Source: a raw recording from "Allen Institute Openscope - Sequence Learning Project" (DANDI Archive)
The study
Head-fixed mice on a running wheel passively watch three 2 s greyscale natural movie clips (A, B, C) while two-photon microscopy images four visual cortical areas at two depths each. Random-order sessions come before and after training sessions, in which A-B-C is repeated for 50 minutes, then random order for 20 minutes.

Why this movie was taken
It is one of many recordings, not chosen for its content, so it may be uneventful. It is from a training session (repeats 125-135 of 500, about 12 min in; one earlier training session). The mouse is an awake 142-day-old male, Cux2-CreERT2;Camk2a-tTA;Ai93, with GCaMP6f in upper-layer excitatory neurons (brighter when a cell fires). One plane in primary visual cortex, 255 µm deep. Left: fluorescence, fixed contrast. Right: same field as dF/F against each pixel's median in this clip, 0% black to +89% white, so decreases and steady activity do not show. Flickering speckle is noise. Pixels 1.17 µm; 142 frames about 0.42 s apart (4 raw frames averaged), 0-59.32 s; smoothed, motion-corrected by the authors. Clips run back to back: A starts at 0.8 s, B at 2.8 s, C at 4.8 s, then A again about every 6 s. Recorded running speed is 0 throughout.

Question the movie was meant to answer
Which cells brighten, when, and does their activity bear any relation to the clips or their order?

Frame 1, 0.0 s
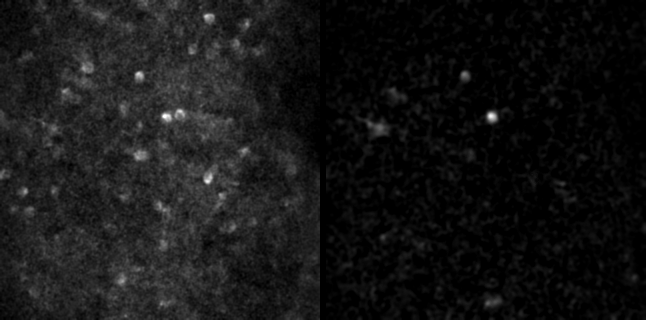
These are pyramidal neurons in upper layers of primary visual cortex, about 255 µm down, probably deep layer 2/3. They receive thalamic drive relayed through layer 4, local recurrent input and feedback from higher areas, while inhibition, known from other work but unlabelled here, keeps their firing sparse. Spikes open voltage-gated calcium channels, and GCaMP6f in the cytoplasm brightens, then fades over several hundred milliseconds, so each 0.42 s frame blurs the spikes together. Some somata appear as rings because the sensor is largely excluded from the nucleus; the haze between them is probably neuropil and out-of-focus cells.

The experiment asks whether cells prefer particular clips, and whether repeating A-B-C makes responses depend on order. Each clip recurs at a fixed place in the cycle, so this segment alone cannot separate the two.

The mouse is stationary and clip C is about 1.2 s in. Activity is sparse: one compact soma is strongly above its median, while its ring-shaped neighbour, bright in raw fluorescence, is not, so baseline brightness does not mean current firing. Another soma is moderately raised, as are a cell with an apparent process toward the left edge and a fainter patch near the bottom. These signals may be driven by C or spontaneous; only recurrence at the same phase would favour a link to the clip.

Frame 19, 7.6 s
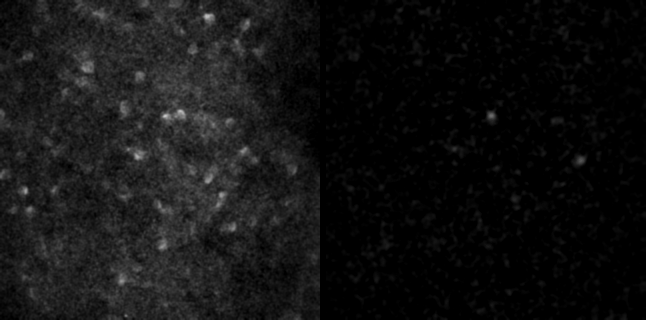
Small, shifting groups of neurons fire, with no clear lock to one clip so far. About 0.5 s into A, a soma above the compact/ring pair fires strongly and the compact cell peaks, but by late A most signals have faded. About 1 s into B, another neuron brightens with several dendrites, probably a burst whose spikes back-propagate and open dendritic calcium channels. It is back near its median just after C begins, consistent with a transient event.

A soma below and to the right of the pair is raised in A, climbs through B to the display ceiling by 4.6 s, and stays near it until 5.9 s, 1.1 s into C, before falling steeply. Calcium left over from B would have faded sooner, so it probably keeps spiking across the clip change. The compact cell is above its median at every sampled moment, so it looks persistently active rather than clip-selective here.

Now, 0.8 s into the next A, firing is sparse. The cell that fired strongly in the first A shows no clear response, which weakens a reliable A response, though one repeat cannot exclude it. A soma to the right peaks about 0.4 to 0.5 s into both A's, strongly each time, but it is also raised from late B into C onset, so early A is at most a preference. Since the mouse stays still, running does not explain these changes.

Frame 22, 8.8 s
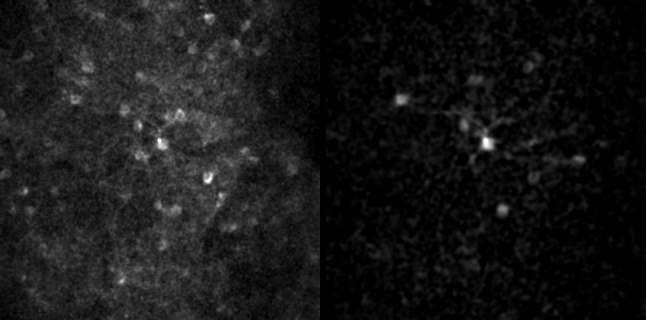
Several upper-layer neurons become active together just as B replaces A, after primary visual cortex had nearly fallen silent in late A. The strongest, a soma just below the compact/ring pair, goes from near its median to the brightest cell within one frame. Several dendrites radiating from it brighten too, suggesting a burst with back-propagating spikes. Three other somata rise at the same time, and faint broader mottling may be neuropil activity. The new scene could drive such synchrony, but so could a spontaneous event. An axial brain movement is less likely, because silent somata across the field keep their contrast.

The soma below and to the right that fired through the first B brightens sharply in raw fluorescence but barely in dF/F, so its clip median is probably high and late A was a relative lull for it. The compact cell weakens by 8.0 s and reaches its median by 8.4 s, so its bout of firing lasted more than 7 s and spanned all three clips. The next B onset, near 14.8 s, tests whether this group recurs.

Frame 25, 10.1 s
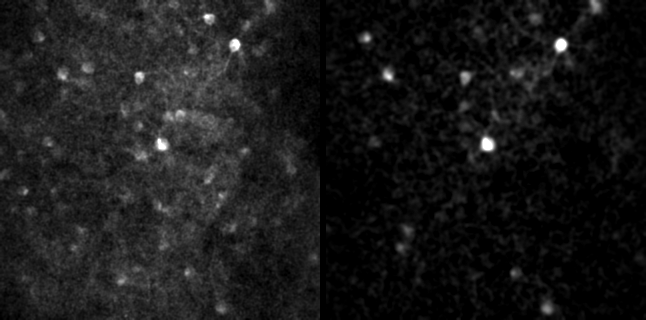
Through the first 1.3 s of B, primary visual cortex passes activity from one sparse group of neurons to another, while one cell keeps firing. The soma below the compact/ring pair stays near or above the display ceiling throughout. Since GCaMP6f normally fades within several hundred milliseconds, it is probably still spiking, although residual calcium adds to the signal. Its dendrites, clear at B onset, are much fainter by 9.3 s, perhaps because calcium clears faster from thin processes or the imaging plane shifted.

Most of its onset partners have faded by then, so they do not behave as one sustained ensemble. A second set follows: an upper-left soma rises first, then a cell at upper right goes from its median to among the brightest within two frames, lighting a process that probably is a dendrite. Other scattered somata join at 9.7–10.1 s. This staggered recruitment could reflect different cells preferring different moments of B, or spontaneous activity; the same order in the next B would favour the clip.

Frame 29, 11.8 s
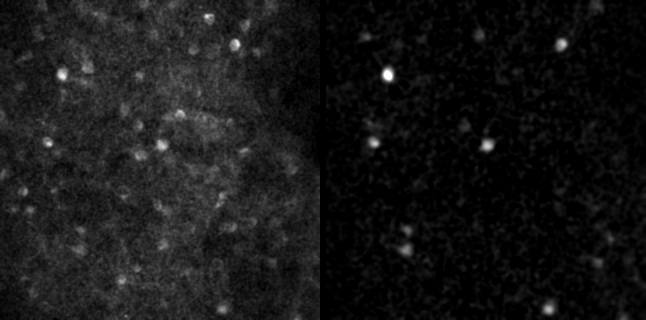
Several upper-layer neurons fire strongly again around the switch from B to C, then activity thins while C continues. The soma just below the compact/ring pair dips in late B, returns to the display ceiling by 10.9 s, about 0.1 s into C, and fades by 11.8 s. Residual calcium alone should only decay, so the rebound probably reflects new spikes. This cell was quiet through the first B and C, so nothing yet says it recurs at this transition; the soma that carried activity from B into C in that cycle was another, further to the right, and it is silent now. A brief shift of the imaging plane could also mimic the dip.

The upper-left soma likewise jumps at 10.9 s, but stays bright to 11.8 s, suggesting continued firing. A soma near the left edge was already rising in late B, so C did not start its response. One lower-left cell flashes only at 10.9 s, while the upper-right cell carries its B activity into C before dimming. C onset near 16.8 s will test these timings.

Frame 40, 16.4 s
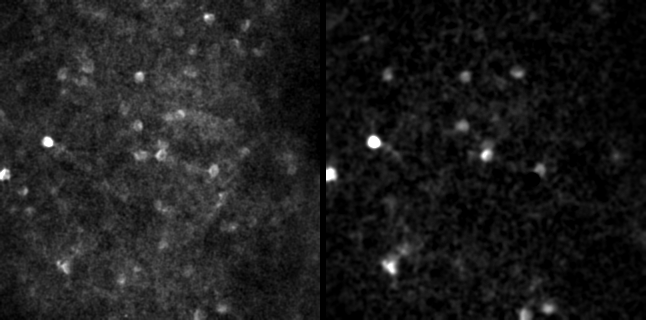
Primary visual cortex passes through its busiest stretch so far, and repeats part of its earlier pattern around the A-to-B switch. Early A recruits first: a top-of-field pyramidal neuron is at the display ceiling from 13.0 to 13.9 s with processes lit, and a centre-left neuron fires with a long dendrite at 13.5 s. Both fade through late A. Then what appears to be the same soma below the compact/ring pair brightens sharply at 14.7 s, with radiating dendrites, one cycle after its burst at 8.8 s. Frame averaging makes it unclear whether B's first images drove it or whether late A, or anticipation, contributed; two events also remain compatible with chance.

Other cells follow the clips less closely. The upper-left soma is raised again in B, but also stayed active from C into A. The upper-right cell shows no response in this B, weakening its apparent B preference. The left-side cell that was already rising in the previous B dips late in C, is back at the ceiling 0.2 s into A and stays near it through late B, probably by repeated spiking.

By 16.4 s about ten somata are strongly raised, including new ones at the left edge and lower left, and a neighbour just below the bursting cell is now the brighter of the two. A dark patch beside another brightening soma is probably the cell that fired through the first B, now silent and far below its own high median.

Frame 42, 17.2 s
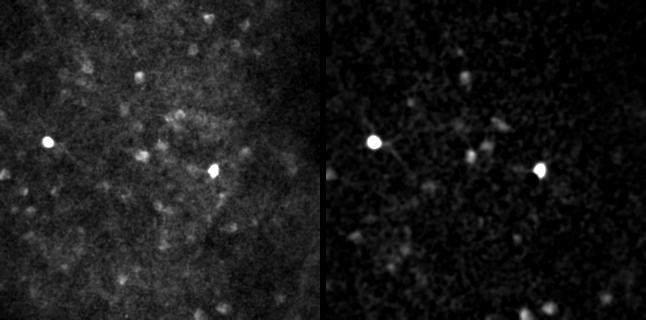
Primary visual cortex changes its active set around the B-to-C switch rather than replaying the previous one. The soma below the compact/ring pair, at the display ceiling at 10.9 s, is only moderately raised at 16.8 s and faint by 17.2 s, so a reliable C-onset response now looks less likely; its repeat around B onset stands.

Instead, a soma to its right climbs from weak to the ceiling by 16.8 s and stays there, briefly lighting a process, probably a dendrite carrying back-propagated spikes. It was already raised in late B and frames are averaged, so C may not have started it. The dark patch touching it is its silent neighbour, well below that cell's own median for several seconds already, so it is no sign of a plane shift, and the strong raw brightening supports real firing.

A soma beside the pair's lower neighbours also rises, then partly fades, while the left-edge and lower-left cells decay as expected after brief firing. The left-side cell stays at ceiling with thin processes visible, so its repeated spiking probably continues from A through B into C, unlike a clip-selective response.

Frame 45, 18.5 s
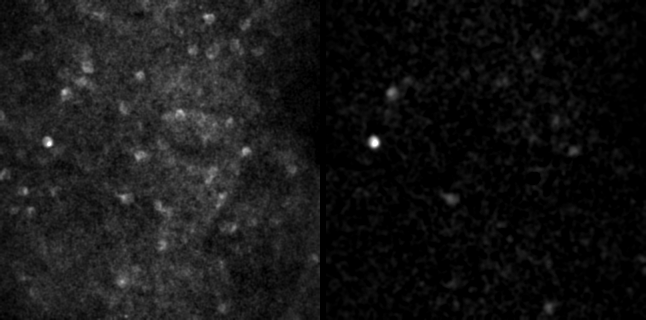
Firing in primary visual cortex thins out through C, as it did after the previous C onset, but different cells carry the last activity. The right-hand soma that was at the ceiling early in C stays there to 17.7 s and fades to near its median within about 0.8 s, a decay that fits a burst that has ended. The ring-shaped neighbour that made the dark patch brightens in raw fluorescence as this happens, while silent somata elsewhere keep their contrast, so its own calcium is probably returning after a long quiet spell.

Brief recruitment continues meanwhile: an upper soma, already raised, peaks at 17.7 s with a thin process. A lower-centre pyramidal neuron then lights its soma and several dendrites at 18.1 s, probably a back-propagating burst. It appears to be the neuron that burst in the same way during the first B, so this cell is not tied to one clip. By 18.5 s its dendrites are gone and only a faint soma remains.

The left-side cell outlasts them all, but its signal is now shrinking and its processes have vanished, so its spiking is probably slowing. Adaptation or inhibition could explain late-clip quiet, as could chance.

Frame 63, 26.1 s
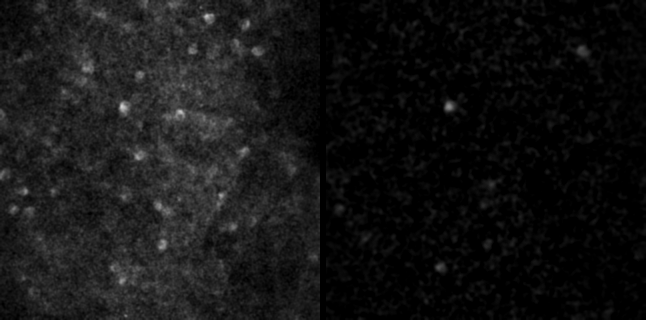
Primary visual cortex does not repeat its B-onset burst this time. From 20.2 to 21.0 s, late A to 0.2 s into B, no soma stands out above its median, and the cells that had been firing since about 8.8 s are silent. I therefore downgrade the two-cycle B-onset repeat to at best unreliable; the population seems to have changed state, not just skipped one onset. The first strong response in B comes later, when a centre-left soma reaches the display ceiling at 21.5 s, 0.7 s into the clip.

Early A is busier. By 1.0 s into A the left-side cell has stopped, while an upper-left and a lower-centre soma reach the ceiling and then fade. The lower-centre soma fires again at about half that strength in the first 0.9 s of the next A; the upper-left one does not.

The centre-left soma is strongly raised early in A at 19.4 s, in B at 21.5 to 21.9 s and 0.8 s into C, and is strongest at 25.2 s, 0.4 s into the next A, with dendrites lit by probable back-propagating spikes. Such broad activity argues against selectivity for one clip, though early A recurs. Late B also brings a lower-right soma with long dendrites, a left-edge soma, and a right-of-centre one that stays raised into C. By 26.1 s, late in A, little remains.

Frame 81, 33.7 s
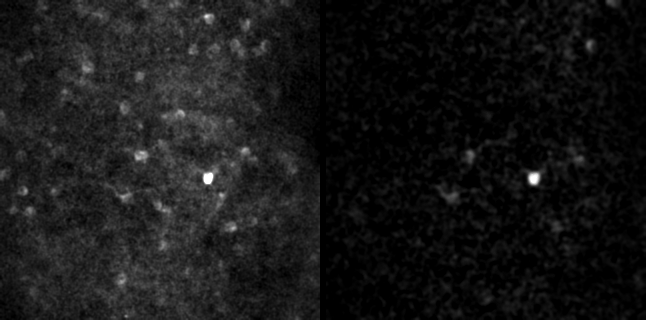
One pyramidal neuron dominates this stretch of primary visual cortex, firing in repeated bursts that cross clip boundaries. Just before, at 26.9 s, the lower-centre soma seen early in A fires 0.1 s into B with a short dendrite, so it is not confined to A. The right-of-centre soma, probably the cell that fired through the first B, is a ring near its median 0.5 s into B. It is at or near the display ceiling by late B, mid-C and early A at 28.6, 29.9 and 31.1 s, but falls to half or less at 29.0 and 30.7 s, so these are separate bursts rather than one slow decay. A curved process, probably a dendrite, runs toward a second soma that brightens early in A, but that does not show the two are connected.

By 32.0 s, late in A, both cells and nearly the whole field are back near their medians. At 33.7 s, 0.9 s into B, the dominant soma is at the ceiling again and two other somata rise with thin processes. Late A has been quieter than the average of its own cycle in every cycle so far, which favours a link to the clips or their order over spontaneous bouts alone. The field is just as subdued early in B at 27.3 s, so recovery seems to wait until several hundred milliseconds into B.

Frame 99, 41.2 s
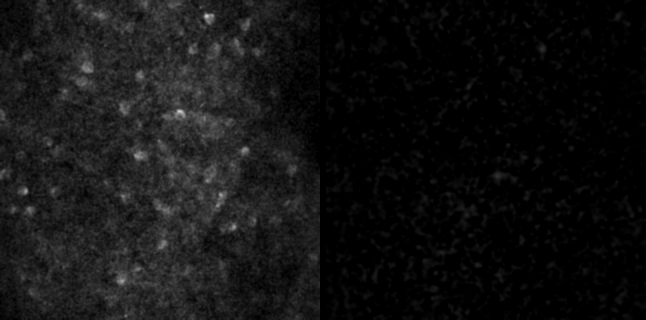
The dominant neuron's firing breaks into shorter bursts, and other pyramidal neurons take brief, strong turns. The largest comes 0.2 s into A at 37.0 s: the centre-left soma saturates and a wide arbor of radiating dendrites lights up, probably by back-propagating spikes, as several other somata rise. The soma stays at the display ceiling to 37.9 s, but its dendrites are largely dark one frame after the peak. The same cell burst 0.4 s into A at 25.2 s, though not in the A between, so early A favours it without guaranteeing a response.

The right-of-centre soma is at the ceiling 0.1 s into C, falls to about a quarter by 36.6 s, and jumps back near the ceiling at 37.0 s, so it also fires afresh as A begins. It is at its median in late A, moderately raised at 39.5 to 40.0 s in B, and quiet again 0.4 s into C. Late-A silence followed by B activity has recurred in this cell in both cycles here, favouring a link to the sequence, although its firing during C varies.

About 1.0 to 1.4 s into C, a lower-centre soma with faint processes and the upper-right soma fire strongly, and both have largely faded by early A. At 41.2 s almost no cell stands out, so C onset does not reliably recruit this population.

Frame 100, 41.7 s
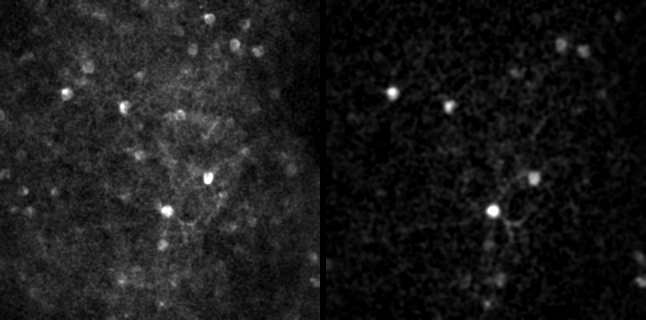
A scattered group of upper-layer neurons becomes active together about 0.8 s into C, just one frame after primary visual cortex looked silent. A lower-centre soma reaches the display ceiling as a branched process beside it appears, probably a dendrite carrying back-propagated spikes. Two upper-left somata also brighten strongly, with weaker rises at upper right, lower right and near the bottom. The right-of-centre soma is brilliant in raw fluorescence but only moderately above its median, so its baseline is probably high.

A late response to C could do this, as could a spontaneous event. This lower-centre cell was also active 1.0 to 1.8 s into the previous C, and the upper-right cell fired then too, which hints at a C link. The neuron that lit its dendrites in C at 18.1 s was a different one, so the recurrence covers two successive cycles, not three.

Silent somata elsewhere keep their contrast across this step, so an axial shift is unlikely to have made the event. The 41.2 s lull, 0.3 s into C, therefore looks like real quiet before recruitment begins.

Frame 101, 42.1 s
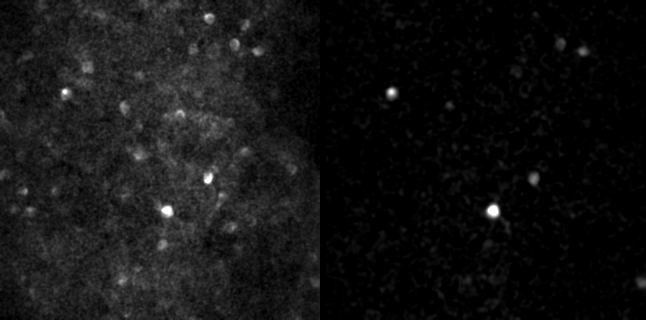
The shared activity in C is already breaking up 1.3 s into the clip, because its members stop at different times. The lower-centre pyramidal neuron stays at the display ceiling, so it is either still spiking or carrying a large calcium load from its burst. The far upper-left soma also remains strong, while the nearer one drops from bright to barely above its median within one frame. That fits a single brief burst followed by GCaMP6f decay. The right-of-centre and upper-right somata fade more gradually, and the weak responders near the bottom are almost gone.

Beside the lower-centre cell, the curved branch disappears but a short stub stays faintly lit. Thin dendrites probably clear calcium faster than the soma, but a small plane shift could also do this: the background dims and a ring to the lower right becomes clearer in raw fluorescence. No new cell joins, so the earlier rise looks like a brief shared event, whether driven by C or spontaneous. C's return near 46.8 s will help decide.

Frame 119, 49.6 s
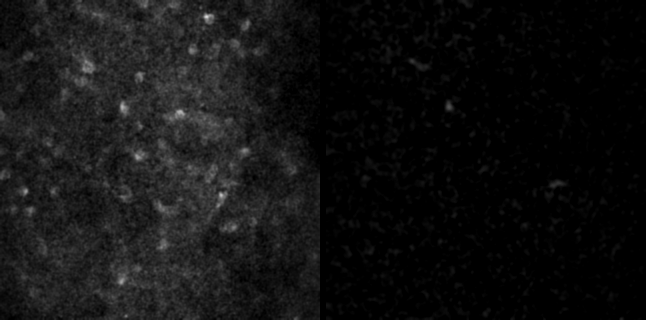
Shared firing revives early in A, dies away by late A, and a brief burst breaks the quiet of the next C. The nearer upper-left pyramidal neuron, which I took to have fired a single burst, reaches the display ceiling 0.4 s into A with faint radiating processes, so it fired again; it is the centre-left cell of earlier A bursts. The far upper-left cell returns to the ceiling with it and the right-of-centre cell strengthens, amid weak mottling that may be neuropil activity. The lower-centre cell returns to its median, consistent with calcium clearing once its burst ended. Another lower-centre soma flashes alone at 44.2 s.

By 44.6 s, late in A, the field is quiet. The far upper-left and right-of-centre somata are raised 0.5 s into B, the latter still moderately at 1.1 s. That is a third successive cycle of late-A quiet then B activity for the right-of-centre cell, but its early-A firing argues against B selectivity.

No cell stands out 0.2 s into C, but at 48.0 s, 1.1 s in, a soma left of centre reaches the ceiling and the upper-right cell is strongly raised; both have mostly faded one frame later. The upper-right cell fired at a similar point of the previous two C's, once weakly, so it is a candidate late-C responder. The lower-centre cell stays silent throughout this C, weakening its C link. The nearer upper-left cell rises again 0.3 s into A, to over half its display ceiling, so its early-A response recurs, weaker.

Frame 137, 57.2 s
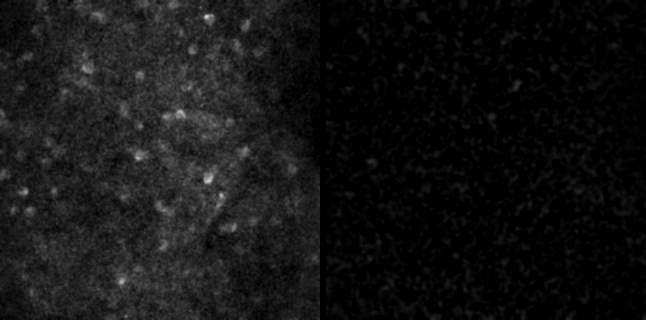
The interval's main event is a shared bout of firing from mid-B into C. At 50.9 s, 0.1 s into B, one right-hand soma is moderately raised in an otherwise silent field. By 52.2 s it is still active, joined by two upper somata, the right-of-centre pyramidal neuron, and the compact cell of the central pair, last strongly active in the opening seconds. The bout peaks at 52.6 s, when an upper soma and the right-of-centre cell are near or at the display ceiling and the compact cell's ring-shaped partner also rises, amid mottling that is probably neuropil activity.

The members stop at different times. By 0.6 s into C the upper and central cells have largely faded, while the right-of-centre cell falls only to about two-thirds of its peak and holds there to 53.9 s, so it probably keeps spiking. A far-right soma joins and is the last one clearly raised, late in C. The right-of-centre cell then fires again 0.2 s into A and halves within a frame.

This cell has now been active in mid-to-late B in six successive cycles, the most consistent timing here. It also fires in C and early A but has been near its median in the last part of every A, so it shows a phase bias, not B selectivity. By late A only a faint left-side soma remains, and at 57.2 s, 0.3 s into B, almost nothing exceeds its median. B onset therefore does not reliably drive these cells.

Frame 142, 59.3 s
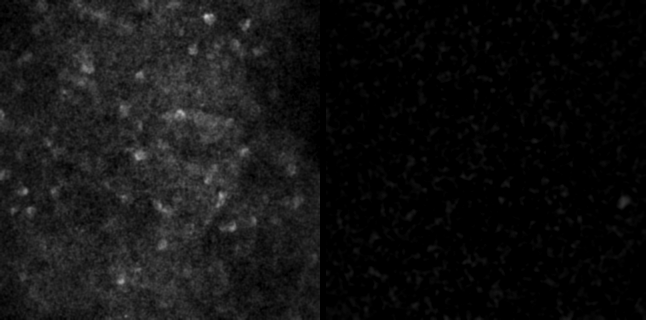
The right-of-centre pyramidal neuron fires again in mid-B, extending the most consistent timing in this recording by another cycle. It sits near its median 0.3 s into B, is at the display ceiling one frame later, falls by more than a third by 58.1 s and is back to median by 58.5 s. That decay fits one brief burst followed by GCaMP6f clearance, unlike its earlier long bouts. An elongated structure beside it peaks one frame later, perhaps a neighbouring cell or process with its own spikes, and a few left-side cells rise weakly with the first burst.

C onset again recruits almost no one: the field is silent at 58.9 s, and 0.4 s into C only a far-right soma is faintly raised, probably the cell last active in the previous C. The right-of-centre soma also fades in raw fluorescence, while silent somata keep their contrast, so it has most likely stopped firing.

Overall, individual cells fire sparsely and irregularly, but the population keeps time with the sequence. The field was dimmer in late A than in early A in all ten cycles, and activity usually recovered only after the first 0.4 s of B. The right-of-centre cell follows this pattern, being active in mid-to-late B in eight of ten cycles. This fixed order cannot separate responses to the clips from responses to their place in the sequence.

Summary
Upper-layer pyramidal neurons in primary visual cortex fired sparsely, and the active set kept changing. Spikes admit calcium, GCaMP6f brightens, and the signal fades over several hundred milliseconds, so each event here is blurred firing rather than single spikes. Visual drive, recurrent excitation and inhibition probably shape who fires, but none was measured.

A right-of-centre cell fired through the first B into C. From about 8.8 to 19 s a different group took over, including a soma that burst around two B onsets (8.8 and 14.7 s) and a left-side cell active from A through B into C; summed activity peaked near 16.4 s. That group then fell silent. The right-of-centre cell returned from about 21.9 s, often in B but also in C and early A. A centre-left cell lit a wide dendritic arbor early in A at 37.0 s, scattered neurons fired together at 41.7 s, and another bout spanned mid-B into C from 52.2 s. By 59.3 s the field was nearly quiet. The mouse stayed still, so running cannot explain these changes.

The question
Partly answered. Neurons brighten in all three clips, mostly for under a second, in small groups. Single cells are unreliable: the burst near B onset failed at 21.0 s, and C onset recruited cells at 10.9 and 16.8 s but almost none at 41.2 or 58.9 s.

Summed activity does follow the sequence. The field is dimmer in late A than in early A in all ten cycles, and usually recovers only after the first 0.4 s of B. About three tracked cells are strongly raised in early A, most of B and early C, against about one in between. The rhythm matches the 6 s cycle and not clearly shorter periods. Cell counts show it too, so stray monitor light is not enough to explain it. The right-of-centre cell fits: active in mid-to-late B in eight of ten cycles, near its median in late A in all ten.

This fixed order cannot separate clip from position. A next-day recording of this mouse, also in fixed order, shows a similar profile. Before training, in random order, activity was again higher in early than late A in nine of ten showings, which suggests clip A's images contribute. C's profile did not match. Effects of training need more sessions.

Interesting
1. One group of cells was active in a single bout of about 10 s. Of 27 cells active in several frames, 11 have over 80% of their signal in one 10 s window (8.4 to 18.5 s; about 4 expected by chance), while the right-of-centre cell was nearly silent. The bout spans nearly two cycles, so an internal state may gate who answers the clips. Silent cells kept their outlines, so a plane change is unlikely. Confidence: high for the bout, low for the cause. Test: follow pupil size and these cells over the whole session.

2. Dendrites light up only briefly. The centre-left soma shows a wide arbor at 37.0 s but almost none at 37.4 to 37.9 s, with the soma still at the display ceiling. The first spikes may invade dendrites most strongly, or thin processes may clear calcium faster. Confidence is moderate. Test: faster imaging of soma and dendrites together.

3. Median-based dF/F hides a busy cell. The right-of-centre soma is bright in raw fluorescence at 0.0 s with no dF/F signal, and it makes a dark patch near 17 s when silent, because its median lies far above its quiet level. Confidence is high. Test: use a low-percentile baseline.

